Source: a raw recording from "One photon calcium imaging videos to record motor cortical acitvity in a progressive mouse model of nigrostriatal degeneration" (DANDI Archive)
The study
The authors image excitatory neurons of the primary motor cortex (M1) repeatedly, at several ages, in freely moving MitoPark mice, a model of progressive nigrostriatal dopamine neuron loss, and in control mice during a reach-to-grasp task.

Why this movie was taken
It is one session of that longitudinal collection, not chosen for what it shows: MitoPark mouse ncb1940, 14-week age point, listed as layer 5 corticospinal neurons. Virally delivered CaMKII-GCaMP6f brightens as calcium rises when a neuron fires. M1, opposite the dominant paw, is seen from the side through a prism GRIN lens with a head-mounted one-photon microscope at 20 Hz. Left: fluorescence at one fixed contrast, with out-of-focus glow; any blood vessels look dark. Right: local dF/F of the same field, with field-wide changes removed and each pixel zeroed at its 25th percentile, from -0.5% (black) to +6.0% (white); vessel edges can show with motion or width changes. The clip is a 59.45 s excerpt (raw frames 7273-8469 of 25255). Seven raw frames are averaged per movie frame (about 0.35 s), so faster events are blurred. No motion or bleaching correction was applied here. Reach times and scale are not given; the view may be rotated or mirrored.

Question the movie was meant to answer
Which neurons in this M1 field change their calcium signal during the session, when, and how does such activity compare across ages and with controls?

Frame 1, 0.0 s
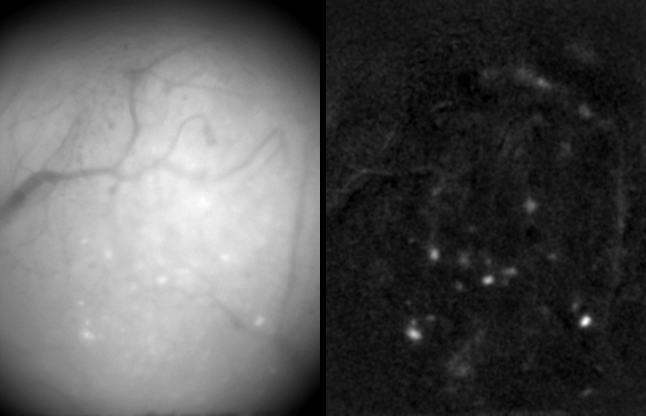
This is motor cortex seen from the side, where excitatory neurons integrate thalamic, cortical and neuromodulatory input. Layer 5 corticospinal cells send the output to spinal circuits that shape reaching and grasping. When such a cell fires, voltage-gated channels admit calcium, which GCaMP6f binds and reports; the signal rises quickly but decays over several hundred milliseconds, so a bright soma marks recent spiking, not single spikes. In MitoPark mice, dopamine neurons progressively fail because their mitochondria are impaired. At 14 weeks, other work places these animals in a phase of declining movement, so the session probes how M1 activity looks as dopamine is being lost.

At this moment activity is sparse: about half a dozen compact, soma-sized spots stand clearly above their own low baselines, strongest in two cells far apart in the vessel-poor half, with a loose cluster between them. Most of the tissue stays near baseline, though silent or unlabelled cells cannot be told apart here. The hazier patches are probably out-of-focus cells or neuropil. A branching vessel supplies the tissue, and its faint outlines in the dF/F probably reflect motion or width changes rather than firing. Whether the mouse is reaching is unknown, and the corticospinal identity comes from the listing, not the image.

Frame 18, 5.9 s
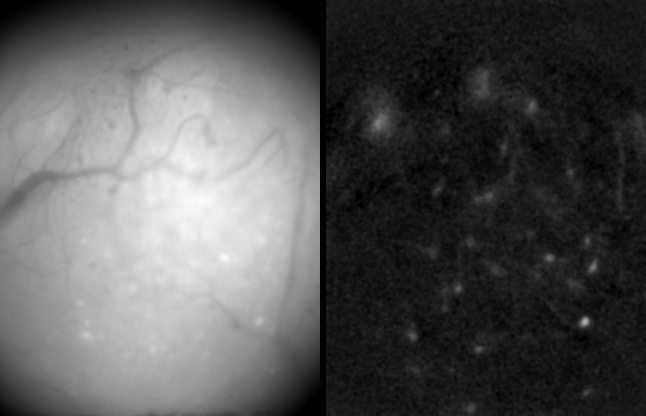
Different neurons take turns firing while one deep cell stays elevated, so this field is not activating as a block. By 1.0 s a soma that was near baseline brightens, with a faint process running up from it. It holds through 2.1 s, then decays over about 3 s, slower than GCaMP6f clearance after one spike, suggesting a burst that tapers off. The deep cell peaks around 2.4–2.8 s and has lost about half of that signal by 5.9 s.

At 2.1–2.8 s a second cell lights nearer the branching vessels, topped by a tapering, beaded column, and fades by 5.9 s. A deeper cell peaks around 3.8 s. Both processes point the same way, as apical dendrites would, so the pia probably lies toward the vessel-rich side. The process could carry back-propagating spikes, although stacked out-of-focus cells could look similar. The spot above the first soma at 0.0 s fades while that soma rises, so it is more likely another cell than its dendrite.

By 5.9 s the original cluster is mostly quiet, smaller signals appear elsewhere, and broad glows arise near the vessels, probably defocused dendrites or cells. No link to reaching can be made.

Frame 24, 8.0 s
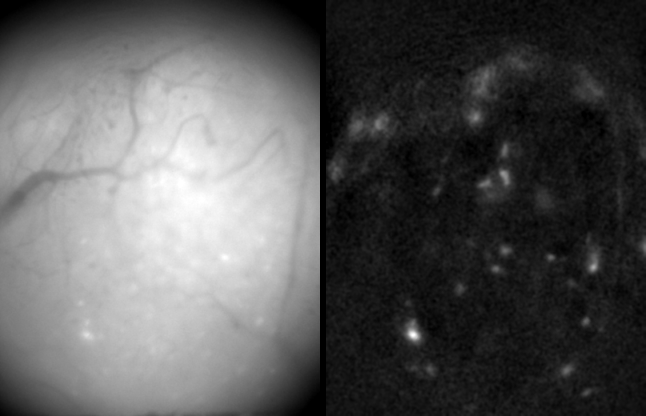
Activity passes mainly to other neurons. Beside the vessel loop, a narrow spot rises from 6.3 s, peaks around 6.6–7.0 s and fades; it overlaps the cell that fired at 2.1 s, so it is either that neuron firing again or one lying almost on top of it. A neighbour brightens by 7.3 s, and a third between them by 8.0 s. This stagger could reflect shared input arriving at cells with different thresholds, or simply independent firing. Some of these small, elongated spots may be dendrites rather than somata.

Among the deeper cells, the one brightest at 5.9 s declines, while another across the field, one of the two strongest at 0.0 s, climbs steadily from about 6.6 s to become the strongest at 8.0 s. GCaMP6f rises much faster than that, so the cell is probably firing repeatedly, with calcium accumulating. It and another active cell extend signal toward the vessel-rich side, supporting the proposed apical orientation.

Near the vessels, the glow spreads into a patchy arc over about 1 s. Defocused apical tufts could produce this. The tissue barely moved sideways meanwhile, so movement is an unlikely cause, but the arc follows the edge of the view and uneven background remains possible.

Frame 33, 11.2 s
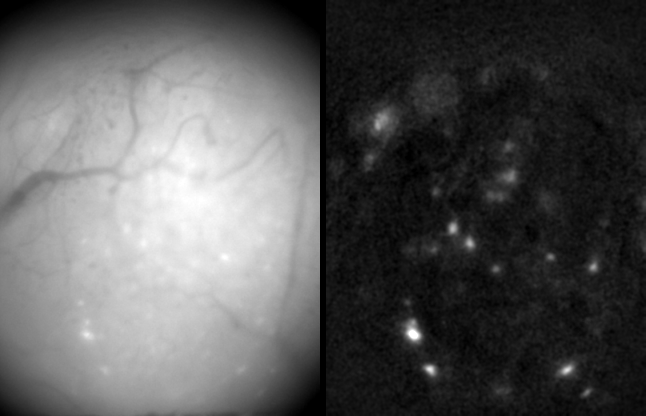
The network passes through a brief lull and then recruits a partly new group of neurons. From 8.4 to 9.8 s the cells beside the vessel loop and the patchy arc fade, while a few deep cells stay active. Between 9.8 and 10.1 s a deep neuron next to the persistently active one brightens sharply, as does a pair of spots near the loop. By 11.2 s two neighbouring somata have joined between these groups. The new deep cell and both somata also brighten in the raw fluorescence, supporting real calcium entry, probably from spike bursts. The persistent cell dims slightly and then climbs again, as renewed firing would produce.

This clustered recruitment could reflect a shared input, but one episode cannot exclude coincidence. Vessel edges appear at 9.8–10.1 s, so the tissue probably shifted slightly; the mouse may have moved, though no reach can be inferred. The arc was already fading by then, which modestly weakens motion as its cause. A broad, faint patch beside the upper vessel remains ambiguous.

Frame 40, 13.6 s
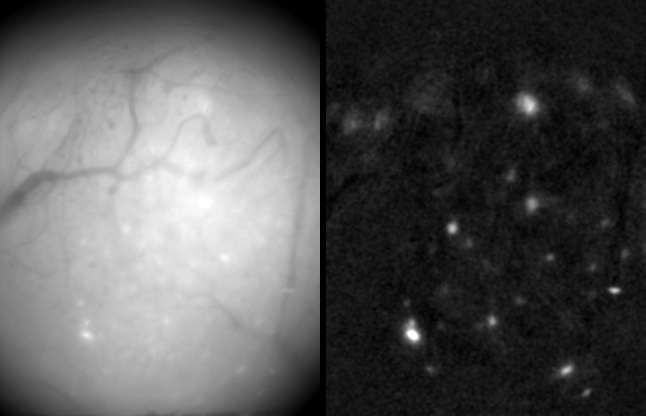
The group recruited around 10-11 s winds down and a new one takes over. The two neighbouring somata, the spots near the loop and one deep neuron dim over about 2 s, consistent with firing that slows or stops while calcium is cleared. One of the two somata brightens again at 13.6 s while its partner keeps fading, so even neighbours that were active together are driven separately. Two other deep cells stay high throughout, probably through continued firing.

At 13.3 s two new sources appear together, one beyond the vessel loop and one deeper, and both strengthen by 13.6 s, when another deep cell joins. Both also brighten in the raw fluorescence, favouring calcium entry over motion. They line up along the proposed apical axis, so they could be the dendrite and soma of one neuron. No process visibly connects them, however, and two cells sharing input fit equally well.

A flat, narrow source beside the long vessel jumps up at 12.6–12.9 s, peaks by 13.3 s and is already falling at 13.6 s, also in the raw fluorescence. A fast rise and slower fall is how a calcium transient behaves, so it is probably a neuron whose outline is distorted, despite looking unlike a soma.

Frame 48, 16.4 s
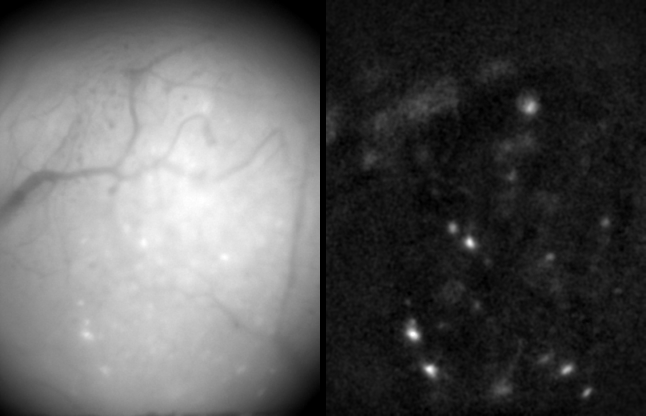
Neighbouring neurons swap activity here. The soma that re-brightened at 13.6 s peaks around 14.0–14.7 s and then dims, while its partner, nearly silent through 15.4 s, rises by 16.1 s and is the stronger at 16.4 s. Separate inputs to adjacent cells would produce this. A deep cell beside the persistently active one brightens over the same 16.1–16.4 s; its gain also shows in the raw fluorescence, favouring renewed spiking.

The two sources that appeared together at 13.3 s now separate: the deeper one fades to a faint haze by 14.7 s, while the one beyond the loop stays bright past 15 s and then slowly declines. This weakens the idea that they are soma and dendrite of one neuron, favouring two cells sharing a brief input.

Several small sources between the deep cells flicker weakly around 14.7–15.4 s. The glow near the upper vessel spreads into a band ending sharply at a vessel branch. The tissue is nearly still, so displacement does not explain it; defocused activity partly screened by the vessel, or a local change in blood volume, remain possible. The flat source beside the long vessel fades over about 2 s, as a calcium transient would.

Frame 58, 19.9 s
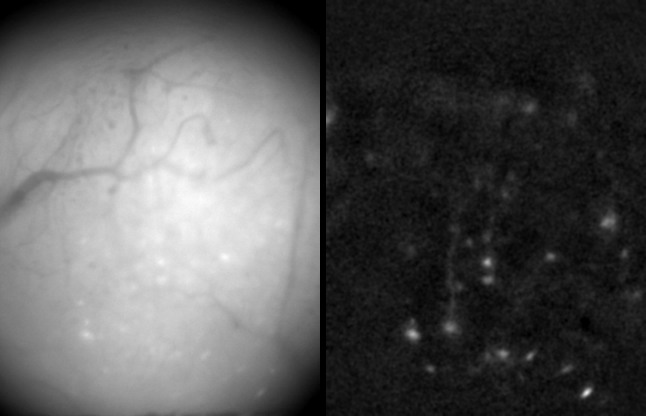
A deep neuron now reveals its shape as it becomes active. Its thin process is faintly visible by 18.2 s, the soma emerges by 18.9 s, and by 19.9 s both are clear, with the process running unbranched toward the vessel-rich side. This is the best evidence so far for an apical dendrite and the proposed pial direction. Calcium along it probably reflects back-propagating spikes or dendritic input; the faint onset cannot show which came first.

Activity also changes hands. The alternating soma pair and one deep cell fade, while two spots aligned along the same axis, just deeper than that pair, strengthen between 19.2 and 19.9 s, and several deep cells join. The persistent cell dims but stays active. The deepest cell roughly doubles its signal between 16.4 and 18.5 s and has declined only slightly by 19.9 s, so it probably fired anew rather than merely holding calcium.

At 18.9 s many vessel edges appear together, so the tissue probably shifted. The new dendrite is seen before and after this, arguing against motion as its source. One deep vessel stays dark through 19.2 s, perhaps from residual displacement or a width change.

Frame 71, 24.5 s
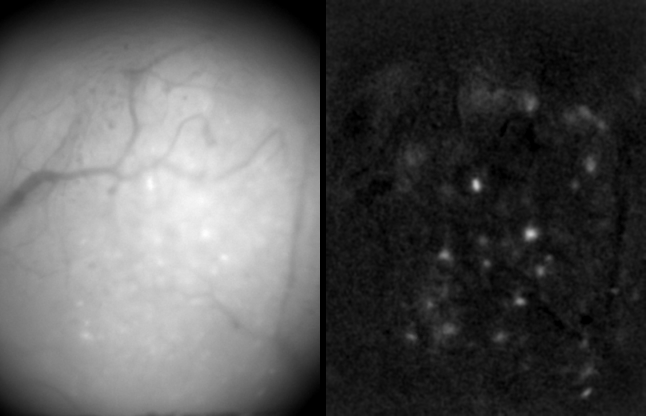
A superficial source, just deep to the main vessel, fires strongly and then a new group of deeper cells is recruited. The superficial source is absent at 21.3 s, the brightest in the field by 22.4 s, and weaker by 24.5 s. It also stands out in the raw fluorescence, so calcium really entered, probably during a spike burst. If the pia lies where proposed, it may not be a layer 5 soma; an upper-layer neuron or a dendrite is possible.

The deep neuron and its apical process stay bright through 21.3 s. By 22.4 s the process has fallen to about half its peak while the soma keeps about 70%, and by 23.8 s the process is nearly gone with the soma near half, consistent with waning firing and faster calcium clearance in the thin dendrite. One mid-depth soma, the one that fired at 1.0 s, is active at 20.6–21.3 s, dims, then re-brightens at 24.5 s as several neighbours join, perhaps through shared input. The persistent and deepest cells weaken.

Several vessels stay dark from 22.4 s, and the tissue lies slightly displaced, by a small fraction of a soma width, through 24.5 s. The band ending at the vessel branch therefore remains ambiguous here.

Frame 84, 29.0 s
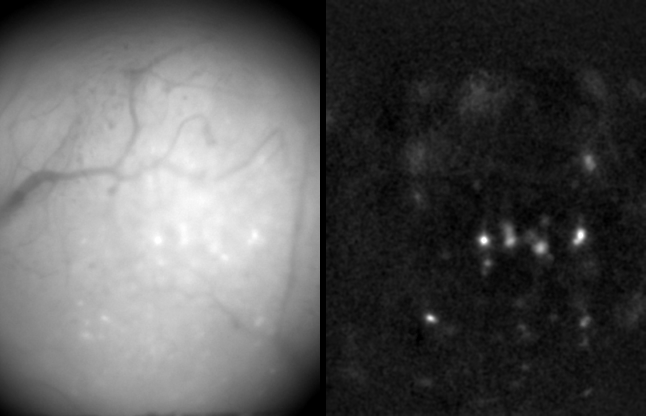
The network goes quiet and then recruits a strong, mostly different group of neurons. The cells active at 24.5 s, including the superficial source, dim to a weak background by 26.6 s. One mid-depth soma then brightens sharply by 27.6 s, along with a weaker source just deeper. A deep cell follows by 28.3 s, and between 28.3 and 29.0 s three more mid-depth sources surge. All stand out in the raw fluorescence too, so they probably fired bursts rather than shifted position.

Four of the brightest sources lie in a row across the proposed apical axis, as neighbouring somata at one cortical depth would. Their near-joint rise suggests shared input, and this second lull-then-recruitment sequence modestly strengthens that idea, though whether it relates to reaching is unknown. The outermost of the four had a faint, aligned process from 27.6 s, before its strong rise, possibly a dendrite.

The darkened vessels recover by 25.9 s, so that displacement or widening was temporary.

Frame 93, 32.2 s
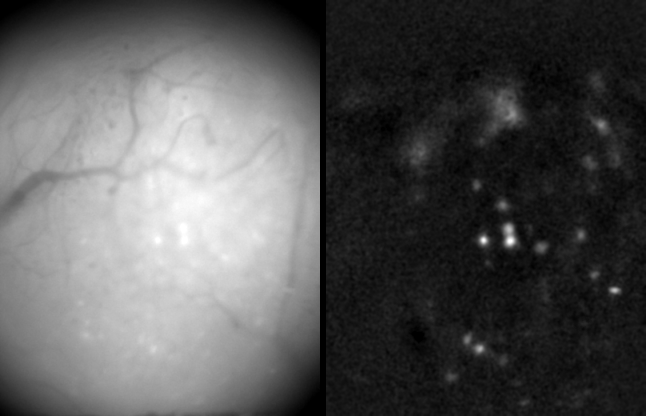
The row of mid-depth neurons recruited together now shuts down one by one, so any shared input that started them did not set how long each kept firing. The outermost cell fades first. Its neighbour peaks around 29.4–30.1 s and then dims, while the second source builds until about 30.1–30.8 s and is still strong at 32.2 s, as is the first. Persistence for several seconds outlasts GCaMP6f clearance, implying continued spiking.

At 29.4–30.1 s, faint parallel processes extend from the two longest-active sources toward the vessel-rich side, supporting apical dendrites on neighbouring pyramidal cells. The second source has a bright companion stacked just above it, either its proximal dendrite or another soma.

The deep cell active at 29.0 s fades to under half its peak by 30.1 s, as a burst that has ended would. Other deep sources take over from 30.8 s, with a different pair prominent by 32.2 s. A textured superficial patch strengthens as the row wanes, so it is probably not simply their dendritic tufts. The flat source beside the long vessel fires again, rising within about 0.7 s from 30.8 s and decaying by 32.2 s, which again looks like a neuronal calcium transient.

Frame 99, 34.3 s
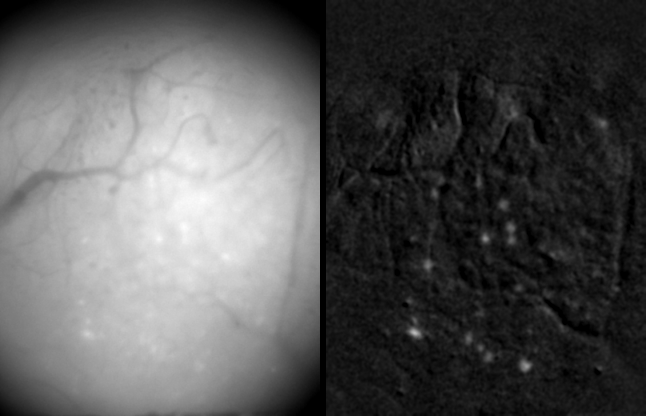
The mid-depth neurons wind down and activity moves to other deep cells. The two long-active sources and the companion stacked above the second dim steadily from 32.5 s but remain visible at 34.3 s. A decline this gradual suggests firing that tapers off rather than one abrupt stop. The second source and its companion fade together, which fits soma and proximal dendrite of one neuron, though two cells with shared input remain possible. A source above them peaks at 32.5–32.9 s, and two deeper ones flare briefly around 32.9 s.

Vessel edges appear abruptly at 33.9 s and persist, so the tissue probably shifted, by about a tenth of a soma width. The fading began earlier and is therefore largely real, as is that of the superficial patch. From about 33.2 s, before the shift, the deep cell that was persistently active in the first 20 s begins to brighten again in the raw fluorescence, favouring renewed spiking after a silence of several seconds; another deep source also strengthens. A new mid-depth spot has a thin line toward the proposed pia, but it appears during the shift, so a vessel edge could mimic a dendrite.

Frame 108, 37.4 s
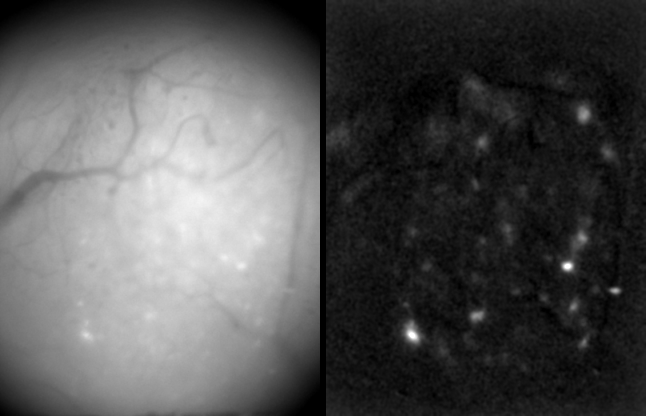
The network passes through one of its deepest lulls, with only two or three sources clearly active at 35.0–35.7 s, and a new group then builds. The persistent deep cell, brightening at 34.3 s, climbs through 35.3 s to a peak around 36.4–36.8 s and stays high at 37.4 s, with a short process toward the proposed pia; a rise this long implies sustained firing. A small central group flares at 35.0–35.7 s and is gone by 36.4 s, more like a brief burst.

On the side near the long vessel, a compact soma appears by 36.4 s and becomes very bright by 37.1–37.4 s, also in the raw fluorescence, so calcium is probably accumulating over repeated spikes. A hazy column just above it is already visible at 35.7 s. This could be dendritic input preceding somatic firing, but a separate defocused cell is equally plausible. Superficial sources beyond the loop join at 37.1 s.

The vessel edges vanish, return at 35.7 s and vanish again, consistent with brief shifts. The doubtful mid-depth spot persists between them and re-brightens at 36.4 s, so it is probably neuronal. The flat source beside the long vessel fires again from 36.0 s with the same fast rise and slower fall.

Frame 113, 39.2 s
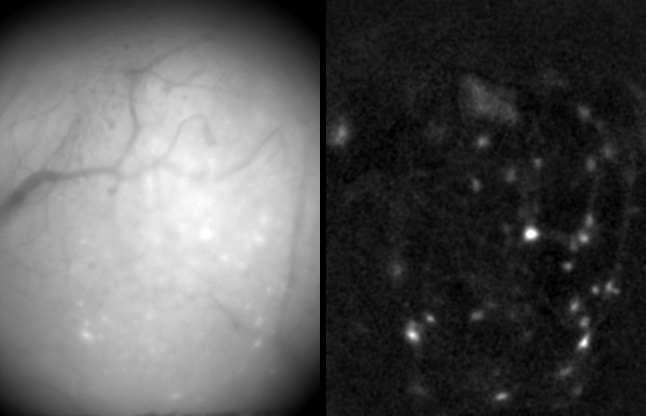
Recruitment now reaches its broadest extent so far, with about fifteen sources active at 38.8–39.2 s, many of them strung along the side near the long vessel. A central mid-depth neuron dominates as the compact soma there quiets. It is the soma that fired at 1.0 s and again at 24.5 s, so activity returns to known cells as well as moving on. It is barely visible at 37.8 s and climbs to become the brightest source by 39.2 s, also standing out in the raw fluorescence. GCaMP6f responds faster than this climb of over 1 s, so calcium is probably accumulating over a spike train. Faint signal extends from it toward the proposed pia by 38.8 s, probably along its apical dendrite.

The compact soma dims from 37.8 s, but the column above it stays active and resolves into several spots, with a thin process reaching a more superficial spot by 38.1 s. This weakens the earlier idea that the column was that soma's dendrite and favours separate cells.

Deep cells turn over too: one pair fades after 37.8 s, while an elongated cell near the long vessel and the deepest source strengthen from 38.5 s. The sharp-edged patch by the upper vessel also brightens, still ambiguous.

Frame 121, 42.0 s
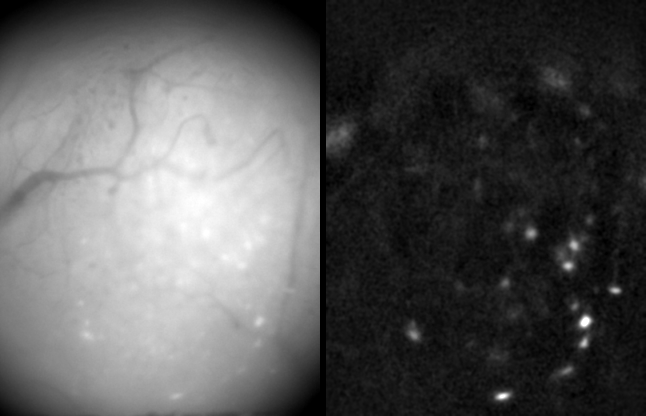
Activity remains broad but shifts deeper: superficial sources fade while deep and mid-depth cells keep the number of active sources at around a dozen. The central neuron peaks by 39.5 s, then dims steadily but remains visible at 42.0 s; a decline this slow outlasts GCaMP6f clearance, so its spiking probably tapers off. The column of spots and most small superficial sources fade too.

In the deep chain near the long vessel, the middle source, the cell that stayed elevated over the first 6 s, climbs from 40.2 s and is clearly strongest by 41.6 s, while those on either side weaken. Their separate time courses favour distinct cells. The deepest source stays high, and two mid-depth neighbours brighten by 42.0 s, also in the raw fluorescence.

The flat source beside the long vessel fires again at 40.6 s. The thin line running from it toward the proposed pia at 40.9–42.0 s follows the vessel and comes and goes with a slight sideways displacement, so it is probably a vessel edge rather than that cell's dendrite.

The ambiguous patch by the upper vessel fades as another superficial patch strengthens, perhaps defocused dendrites or movement.

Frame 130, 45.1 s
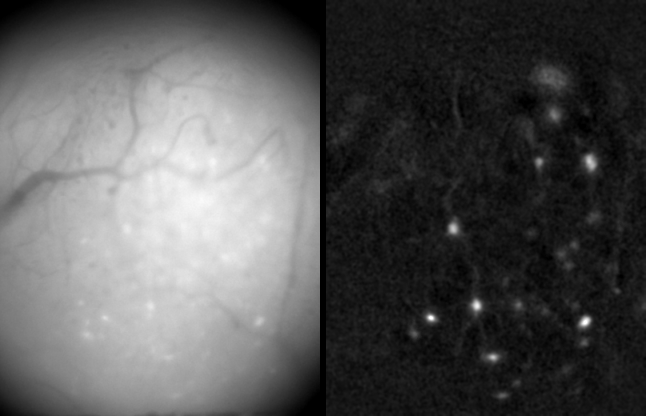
Activity in the mid-depth group subsides while the deep cell near the long vessel stays high, and further neurons are recruited at several depths. The mid-depth cells dim steadily from 42.7 s. A deep cell that fired at 28.3 s, faint at 43.4 s, is bright by 44.1 s, when a source near the vessel loop also appears. By 44.8 s two more deep neurons, a mid-depth soma and a superficial source have joined; that soma is one of the alternating pair of 11–16 s. Their somata also brighten in the raw fluorescence, so they probably fired spike bursts. The field never falls quiet beforehand, so this is a changeover between overlapping groups rather than recovery from a lull; shared input is possible, but the staggered onsets do not require it.

One deep neuron now shows pyramidal form: by 45.1 s a process runs toward the proposed pia and two fainter ones diverge below, probably apical and basal dendrites. This supports the proposed cortical orientation. The apical process passes toward the mid-depth soma, but a connection cannot be inferred.

The flat source beside the long vessel has nearly decayed by 45.1 s, while a faint line again runs along the vessel as other vessel edges appear.

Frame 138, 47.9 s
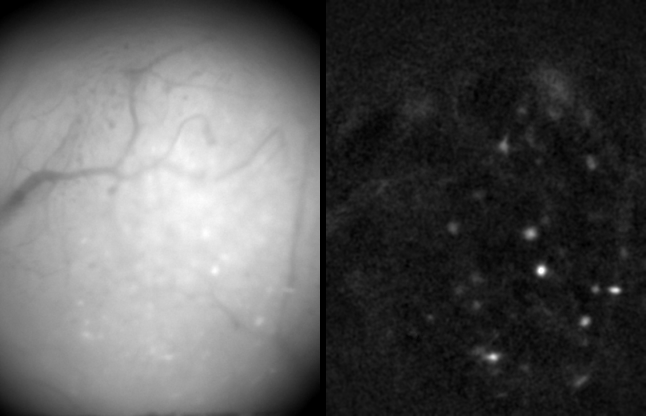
The neurons recruited around 44–45 s wind down, and firing passes to two central mid-depth neurons. The mid-depth soma peaks at 45.5 s, when a curved process toward the proposed pia is clearest, then fades over about 2 s. The process fades before the soma, as do those of the deep pyramidal cell, which fits faster calcium clearance from thin dendrites. A cluster of small deep sources flickers at 46.2–46.9 s.

The two central neurons, one of them the cell that dominated at 39.2 s, are barely visible at 46.5 s and start together, also in the raw fluorescence, probably during spike trains. The shallower one peaks at 47.2 s and is already dimming as the deeper one builds to 47.9 s, so shared input may start their firing without setting its duration. At 47.9 s a deep cell re-brightens, and a superficial source with a short tapering process appears where a cell topped by a tapering column fired at 2.1 s, probably the same neuron.

The flat source beside the long vessel fires alongside the central pair, without the line along the vessel, further favouring a neuron; its flattened shape could be off-axis lens distortion.

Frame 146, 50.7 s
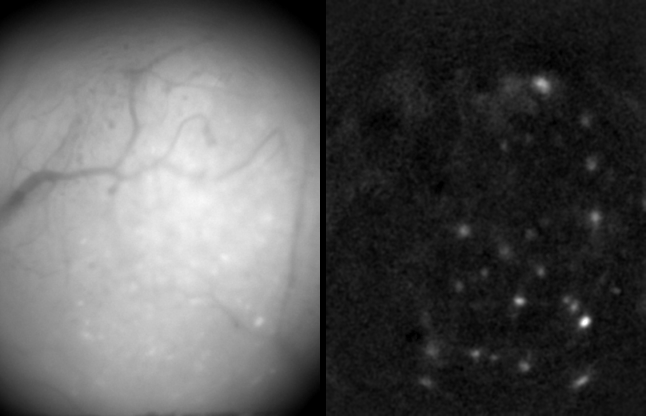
The network falls into a lull and then recruits a broad, mostly different group of neurons. The central pair, the deep cell that had re-brightened and the superficial source with its tapering process all fade, but from different peaks: the shallower central cell from 47.2 s, the deeper one from 47.9 s, the other two from 48.3 s. Each then decays smoothly over about 2 s, so their joint dimming by 49.0 s reflects bursts that ended at slightly different times while calcium cleared, not a common stop. The deep cell near the long vessel stays active and strengthens by 49.7 s, also in the raw fluorescence, supporting renewed spiking and arguing against a general loss of focus. Around 49.7 s only about four sources are clearly active.

A superficial haze appears at 49.7 s and a compact source emerges from it by 50.4 s, so at least part of that glow is probably neuronal. Between 50.4 and 50.7 s, further cells join at several depths. This lull-then-recruitment sequence again fits shared input, with staggered onsets.

The flat source fades with the central pair as a vessel edge appears nearby at 49.3 s, further favouring a neuronal source.

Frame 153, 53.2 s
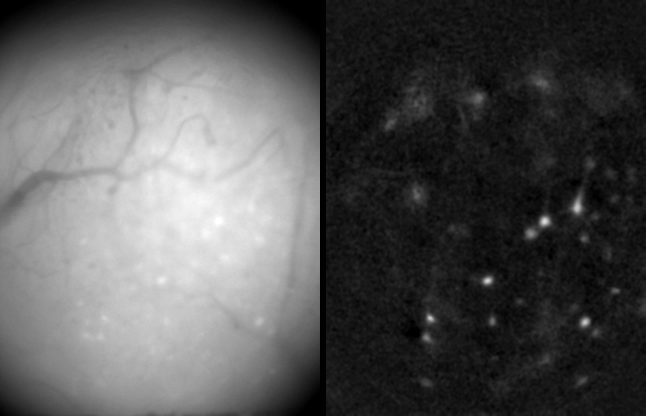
The group recruited at 50.4–50.7 s does not fire on together; activity passes to new cells in steps, so this recruitment spreads over more than 2 s. A deep central neuron switches on between 51.1 and 51.4 s, peaks by 51.8 s and then dims slowly. Its steep rise, also clear in the raw fluorescence, suggests a strong spike burst with firing that tapers off. Another deep cell rises with it, and a third follows by 52.5 s. In the mid-depth group, one soma appears by 51.8 s and begins to fade as its adjacent neighbour brightens from 52.8 s, so the two probably receive separate drive.

A neuron with pyramidal form appears by 52.5 s, and its soma and tapering apical dendrite strengthen together through 53.2 s, probably as spikes back-propagate. The dendrite points toward a more superficial spot that was already active at 50.7 s without this soma, so that spot is probably another cell. Vessel edges at 51.1–51.8 s indicate slight movement, but the dendrite outlasts most of them.

